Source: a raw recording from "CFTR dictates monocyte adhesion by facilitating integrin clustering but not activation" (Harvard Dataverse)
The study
The authors examine whether and how the chloride channel CFTR, mutated in cystic fibrosis, affects monocyte adhesion and the integrins involved. Flow-chamber recordings were made on three days, with or without the chemokine CCL2 and with 0, 10 or 50 µM CFTR inhibitor.

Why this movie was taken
It is one of many fields recorded to compare these conditions; it was not chosen for what it shows. Here monocytes (source not recorded; human blood monocytes elsewhere in the study) received 50 µM inhibitor (compound and timing not recorded) with CCL2. The paper describes a chamber coated with P-selectin and ICAM-1. Single-panel greyscale transmitted light with DIC-like relief; no fluorescence, and integrins are not labelled. Dark bands at top or bottom, where present, appear to be channel walls. Flow runs right to left (inferred); shear stress and time since flow began are unknown. 512 x 512 px, about 0.97 µm per pixel (inferred); 30 raw frames, 0.1 s apart (inferred), 0 to 2.9 s, without registration or shading correction. No addition is recorded during the movie. Cell density differs between fields. 'Adherence' names the assay, not each cell's behaviour.

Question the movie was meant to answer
In this condition, which cells stay in place and which move under flow, and how, over about 3 s?

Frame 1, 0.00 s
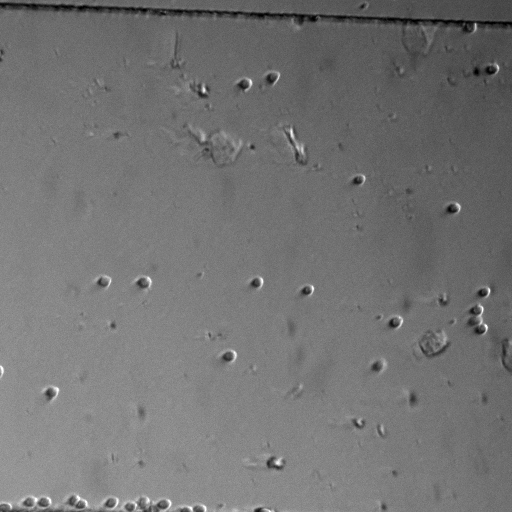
Monocytes are meeting a stand-in for inflamed vessel wall, coated with P-selectin and ICAM-1 and swept by flow. In other leukocyte work, PSGL-1 on the cell forms quick, breakable bonds with P-selectin, so cells tether and roll. CCL2 then signals through CCR2 to shift β2 integrins such as LFA-1 and Mac-1 toward high affinity for ICAM-1, and rolling becomes arrest. The experiment asks whether this last step still works when CFTR is inhibited, here at 50 µM with CCL2 present. Integrins are unlabelled, so only cell behaviour can report on them.

About twenty monocytes lie scattered, mostly singly, over the open floor, with a cluster of three or four and a row along the lower channel edge, where slower near-wall flow may let cells collect. Nearly all are compact and rounded, roughly 12–14 µm across by their DIC relief, with no obvious broad lamella, so they have not visibly spread. A rounded cell could be rolling, newly arrested or weakly held, and one frame cannot separate these. The larger, textured, flattened bodies are probably spread cells or cell remnants. Faint, blurred shapes may be out-of-focus material; whether any of it is moving must come from later frames.

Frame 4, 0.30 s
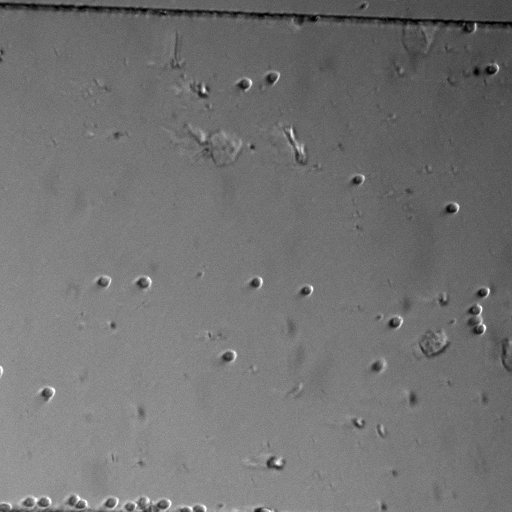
Bonds to the coated floor are holding most monocytes against the flow, while at least one cell yields to it in the manner of rolling. The single monocyte in the lower left moves about 3–4 µm downstream, mostly early in the interval. That averages roughly 12 µm/s, probably far slower than a free cell near the wall, though the shear is unknown. Such slow, uneven travel fits P-selectin bonds breaking at the rear as new ones form ahead, but the bonds themselves are not visible.

A few others, including two members of the right-hand cluster and the lone cell above it, shift only about 1–1.5 µm downstream. They may be creeping on breakable bonds, while the clustermate between the two stays put, so contact with neighbours does not make the group move as one. Most of the remaining rounded cells and the edge row hold position, but 0.3 s cannot separate integrin arrest from a pause in rolling. The textured bodies and blurred shapes also stay fixed.

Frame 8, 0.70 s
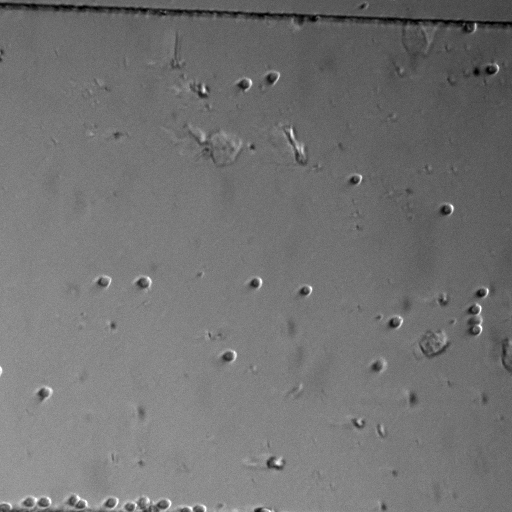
More monocytes are giving way to the flow, and they do so independently, as expected if each depends on its own few bonds. The lone cell well above the right-hand cluster barely moves at first, then advances about 5 µm downstream, with its largest step between 0.4 and 0.5 s and a sideways shift of about 1 µm. The lowest cluster cell also starts late and moves about 3–4 µm, drawing level with its fixed neighbour, which stays put. This supports the earlier suggestion that these cells were creeping. Stop-and-go travel fits rear P-selectin bonds failing and new ones catching the cell, although weak integrin bonds could also contribute.

The lower-left roller averages roughly 8 µm/s, but unevenly, almost stalling until 0.4 s and then speeding up. A cell farther upstream of it, in the upper right half of the channel, moves 2–3 µm. Two mid-channel cells shift only about 1 µm or less. Most others, including the edge row, hold fast, so flow does not displace all cells equally. The holders may have integrin-supported arrest despite the inhibitor, but pauses could last longer than this.

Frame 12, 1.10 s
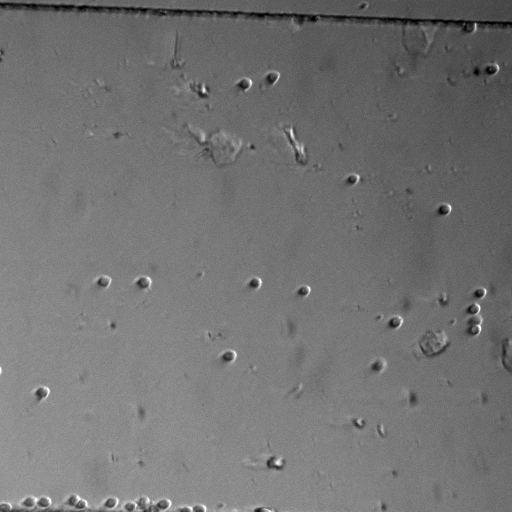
Movement on the floor has slowed, and the mobile monocytes now advance in small steps, so adhesive bonds are probably carrying them through short slips rather than releasing them. The lower-left roller gains about 2–3 µm, mostly early, then nearly stalls; its average has fallen from roughly 12 to 8 to 6 µm/s. That could be early integrin engagement with ICAM-1 or simply a longer pause between P-selectin bond failures.

The more downstream of the two lone cells in the upper right half shows the opposite timing, creeping less than 1 µm over 0.3 s and then slipping nearly 2 µm in the last 0.1 s. This favours catch-and-release over smooth rolling. The lone cell above the cluster and the cluster's top member creep about 2 µm, and one of the two mid-channel cells about 1.5 µm, while two other cluster cells shift only about 1 µm.

The upper pair, the left pair and the edge row still hold. They have now resisted flow for 1.1 s, which is compatible with firm adhesion despite the inhibitor, but the late slip shows that a pause can still end.

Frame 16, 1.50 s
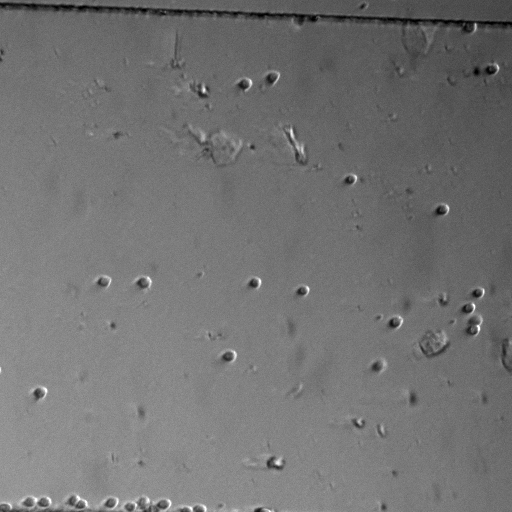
One bond-held monocyte in the right-hand cluster breaks loose and is recaptured. The cell just above the fixed, softer-focused member moves less than 1 µm over about 0.2 s, then slips more than 3 µm downstream between 1.30 and 1.40 s, nearly 5 µm over the whole interval, and nearly stops again. It also edges about 1 µm sideways, away from that fixed neighbour. Sudden release and quick recapture fit a few load-bearing tethers failing, probably P-selectin bonds; in other work, breaking a single tether makes a rolling neutrophil jump forward (PMC4928115). Because the cell had been lying against a neighbour that does not move, loss of that contact could have contributed.

Elsewhere motion is a gentler creep. The lower-left roller, the two lone cells in the upper right half and the uppermost cluster cell each advance about 2 µm, and one mid-channel cell about 1 µm. The roller's average stays near 5–6 µm/s, so its earlier near-stall was not lasting arrest, which weakens the suggestion of early integrin engagement.

The upper pair, left pair and edge row show no clear displacement after 1.5 s. Firm adhesion despite the inhibitor is increasingly plausible for them, but integrin involvement remains inferred.

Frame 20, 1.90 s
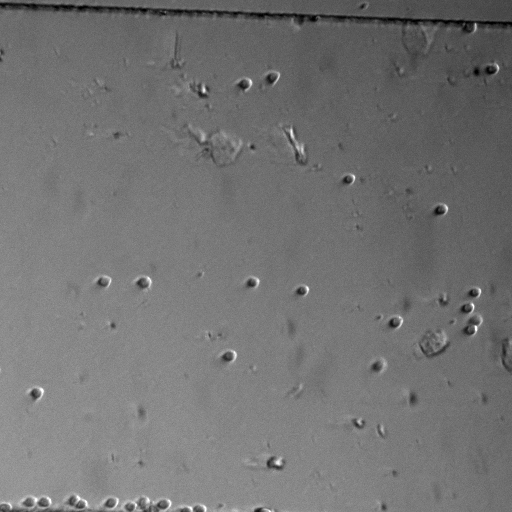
The monocyte that broke loose and was recaptured in the last interval now stays caught, moving less than about 1 µm in 0.4 s, so its new bonds are bearing the load for now. Its clustermates take over the slipping. The uppermost advances about 3 µm, mostly after the first 0.1 s, and the lowest, nearly still at first, then slips about 2–3 µm past the fixed, softer-focused member. This alternation again suggests that each cell's own floor bonds set its timing, probably P-selectin tethers failing at random under a shared flow.

The lower-left roller covers about 3 µm in small steps, near 8 µm/s, so its earlier slowing has not progressed to arrest. One mid-channel cell and the more downstream lone cell creep about 2 µm, while the other of each type moves 1 µm or less.

The upper pair, left pair and edge row still hold after 1.9 s and remain rounded. With no cell clearly switching from rolling to lasting arrest, holders and movers look like largely separate groups on this timescale, though arrest may predate the recording.

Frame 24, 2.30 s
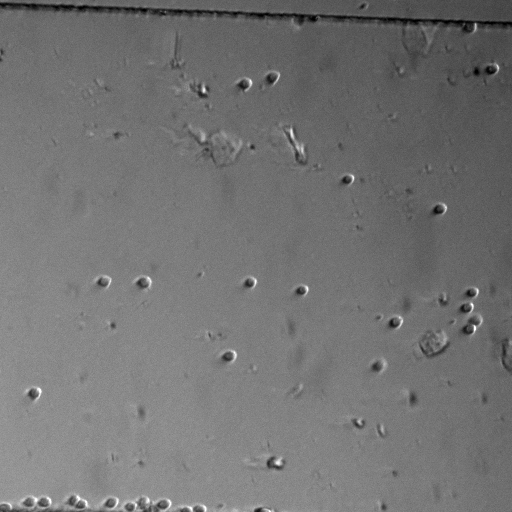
Most mobile monocytes keep creeping, but one mid-channel cell slips abruptly and is caught again. The more downstream of the mid-channel pair covers nearly 2 µm between 1.90 and 2.00 s, about 19 µm/s for that step, then adds only about 0.5 µm in the next 0.3 s. This is a smaller version of the cluster cell's earlier release and recapture, so enough floor bonds probably survive or re-form after each failure to limit the slip. The uppermost cluster member advances about 2.5 µm, mostly in the first 0.2 s, and the lower-left roller about 2 µm, near 5–6 µm/s. The more downstream lone cell nearly holds for about 0.2 s, then moves almost 1 µm, while its upstream partner creeps about 1 µm steadily. The recaptured cluster cell inches forward by less than 1 µm, so its capture slowed it but was not complete arrest. A cell at the downstream border of the view has now slid out of sight.

Several single monocytes on the open floor, including one just downstream of the cluster, remain fixed and rounded close to movers, as do the upper and left pairs. Sheltered flow might help the edge row, but is a poor explanation for these open-floor holders; stronger or more numerous bonds, possibly integrin–ICAM-1, fit better. Arrest despite the inhibitor thus remains plausible, although 2.3 s cannot exclude long pauses.

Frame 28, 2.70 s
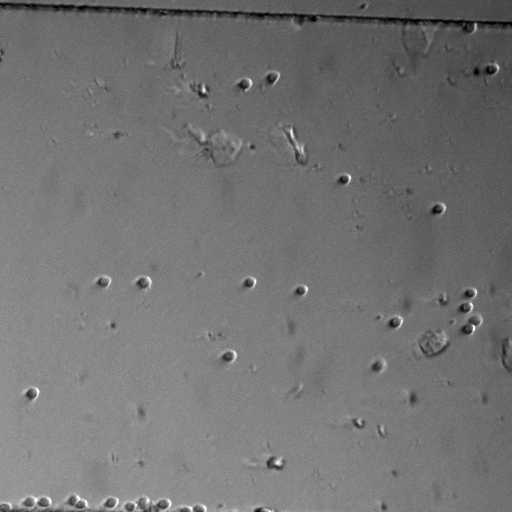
Monocytes in the mobile group keep trading bonds with the floor, and which of them slips changes again. The more downstream of the two lone cells in the upper right half now advances about 3 µm, most of it in the first 0.2 s, while its upstream partner creeps about 1 µm. The uppermost cluster cell gains about 1.5 µm and its two mobile clustermates about 1 µm or less each, whereas the mid-channel pair nearly stalls. Random failure and renewal of a few P-selectin bonds per cell remains the simplest explanation.

The lower-left cell moves about 2 µm, near 5 µm/s. Its total travel of about 19 µm would be only around half a turn, so "rolling" is inferred from speed; sliding or tether slippage is possible.

The upper and left pairs, other open-floor holders and edge row have stayed put for 2.7 s without visible spreading. Lasting adhesion with inhibitor present is therefore plausible, but this field alone cannot show whether CFTR inhibition reduced it or which integrin holds them.

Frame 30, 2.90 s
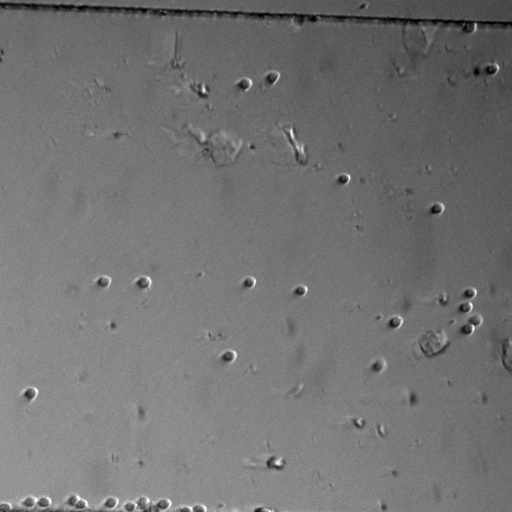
The monocyte population ends the recording still split between cells that creep on renewing floor bonds and cells that do not yield. The lower-left cell gains a little over 1 µm in two similar steps, near 6–7 µm/s. The more upstream lone cell in the upper right half creeps about 1.5 µm and its downstream partner about half that, while the mid-channel pair and the mobile cluster cells move only about 0.3–0.6 µm. These last steps are small, but they are all downstream and larger than any movement of the holders over the whole recording, so even the slowest movers have not fully stopped.

The upper and left pairs, several other open-floor cells and the edge row have held for the full 2.9 s, within about 0.1 µm. No mover has clearly converted to lasting arrest, and no holder has let go. The simplest reading is P-selectin-supported creep beside firmer, probably integrin-supported adhesion that formed before recording and persists despite the inhibitor. Whether CFTR inhibition lowers the fraction that arrests requires comparison with fields that have CCL2 but no inhibitor.

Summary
Monocytes here are held against flow by bonds to a P-selectin and ICAM-1 coated floor. In other leukocyte systems, short-lived PSGL-1–P-selectin bonds allow rolling. Chemokine signalling then activates β2 integrins, which bind ICAM-1 and stop the cell.

Two behaviours coexisted from 0 to 2.9 s. Eight tracked cells crept downstream, covering roughly 6–20 µm (about 2–7 µm/s). The lower-left cell went farthest. Many others, including the upper and left pairs and the edge row, stayed within about 0.1 µm. Creep was irregular and unsynchronised: a lone cell jumped at 0.4–0.5 s, a cluster cell slipped over 3 µm at 1.3–1.4 s and then only inched on, and a mid-channel cell slipped nearly 2 µm at 1.9–2.0 s. Such slips fit a few tethers failing and re-forming, probably on P-selectin; breaking one tether makes a rolling neutrophil jump (PMC4928115). No mover clearly reached lasting arrest, and no holder let go. The holders had probably arrested before recording, perhaps through integrins, despite the inhibitor.

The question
Partly answered. The upper pair, left pair, several open-floor cells, the soft-focused cluster member and the edge row stayed in place (compare 0.00 and 2.90 s). The lower-left cell, two lone upper-right cells, the mid-channel pair and three cluster cells moved downstream in uneven steps (0.70, 1.50, 2.00 and 2.90 s). A further cell at the downstream border slid out of view by about 2.3 s. How they move is less clear: slow, interrupted travel suggests adhesive rolling, but rotation is not resolved and slippage is possible.

Three seconds cannot prove permanent arrest. In an 18 s recording with inhibitor but no CCL2, at least 9 of 75 cells that had held for 2.9 s later left their places. Nor can one field stand for the condition: 7 of 288 and 10 of 80 detected cells moved in two other fields with CCL2 and inhibitor, against 30 of 48 and 26 of 54 in two with neither. These few fields suggest that CCL2 still favours holding with inhibitor present. CFTR's own effect needs CCL2 fields without inhibitor, and the integrin stays unidentified.

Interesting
1. The creep may already be integrin-assisted. With P-selectin-bound neutrophils and HL-60 cells, adding ICAM-1 slows rolling and lengthens stops (PMC10164934), so the movers need not ride on P-selectin alone. Confidence is low, and nothing here separates the two. The movers do not clearly slow together: their mean speed fell from about 5 to 3 µm/s, but three cells account for most of it and two sped up. Minutes-long recordings with flow-tracer beads, with and without β2-blocking antibody or ICAM-1, would test this.

2. One cluster cell slid past a fixed neighbour without dragging it, while the cell on the neighbour's other side drifted about 3 µm sideways away from it. The passage is clear (0.00 to 2.30 s), so any cell–cell bond is probably weak beside the neighbour's floor adhesion, although the fixed body's softer focus leaves its identity open. Higher-magnification imaging at several focal planes with a viability and CD14 stain would test this.

3. Holders and movers share open floor and a rounded shape, so spreading does not visibly distinguish them. They may differ in integrin activation or clustering, selectin ligand, monocyte subset or time since landing; I am moderately sure of the split, unsure of the cause. Related work reports that CFTR-deficient monocytes activate their integrins but cluster them poorly (PMC13685610). Activation-reporting β2 antibodies with imaging of integrin clusters, CD14/CD16 labelling and landing-time tracking, with and without inhibitor, would help.

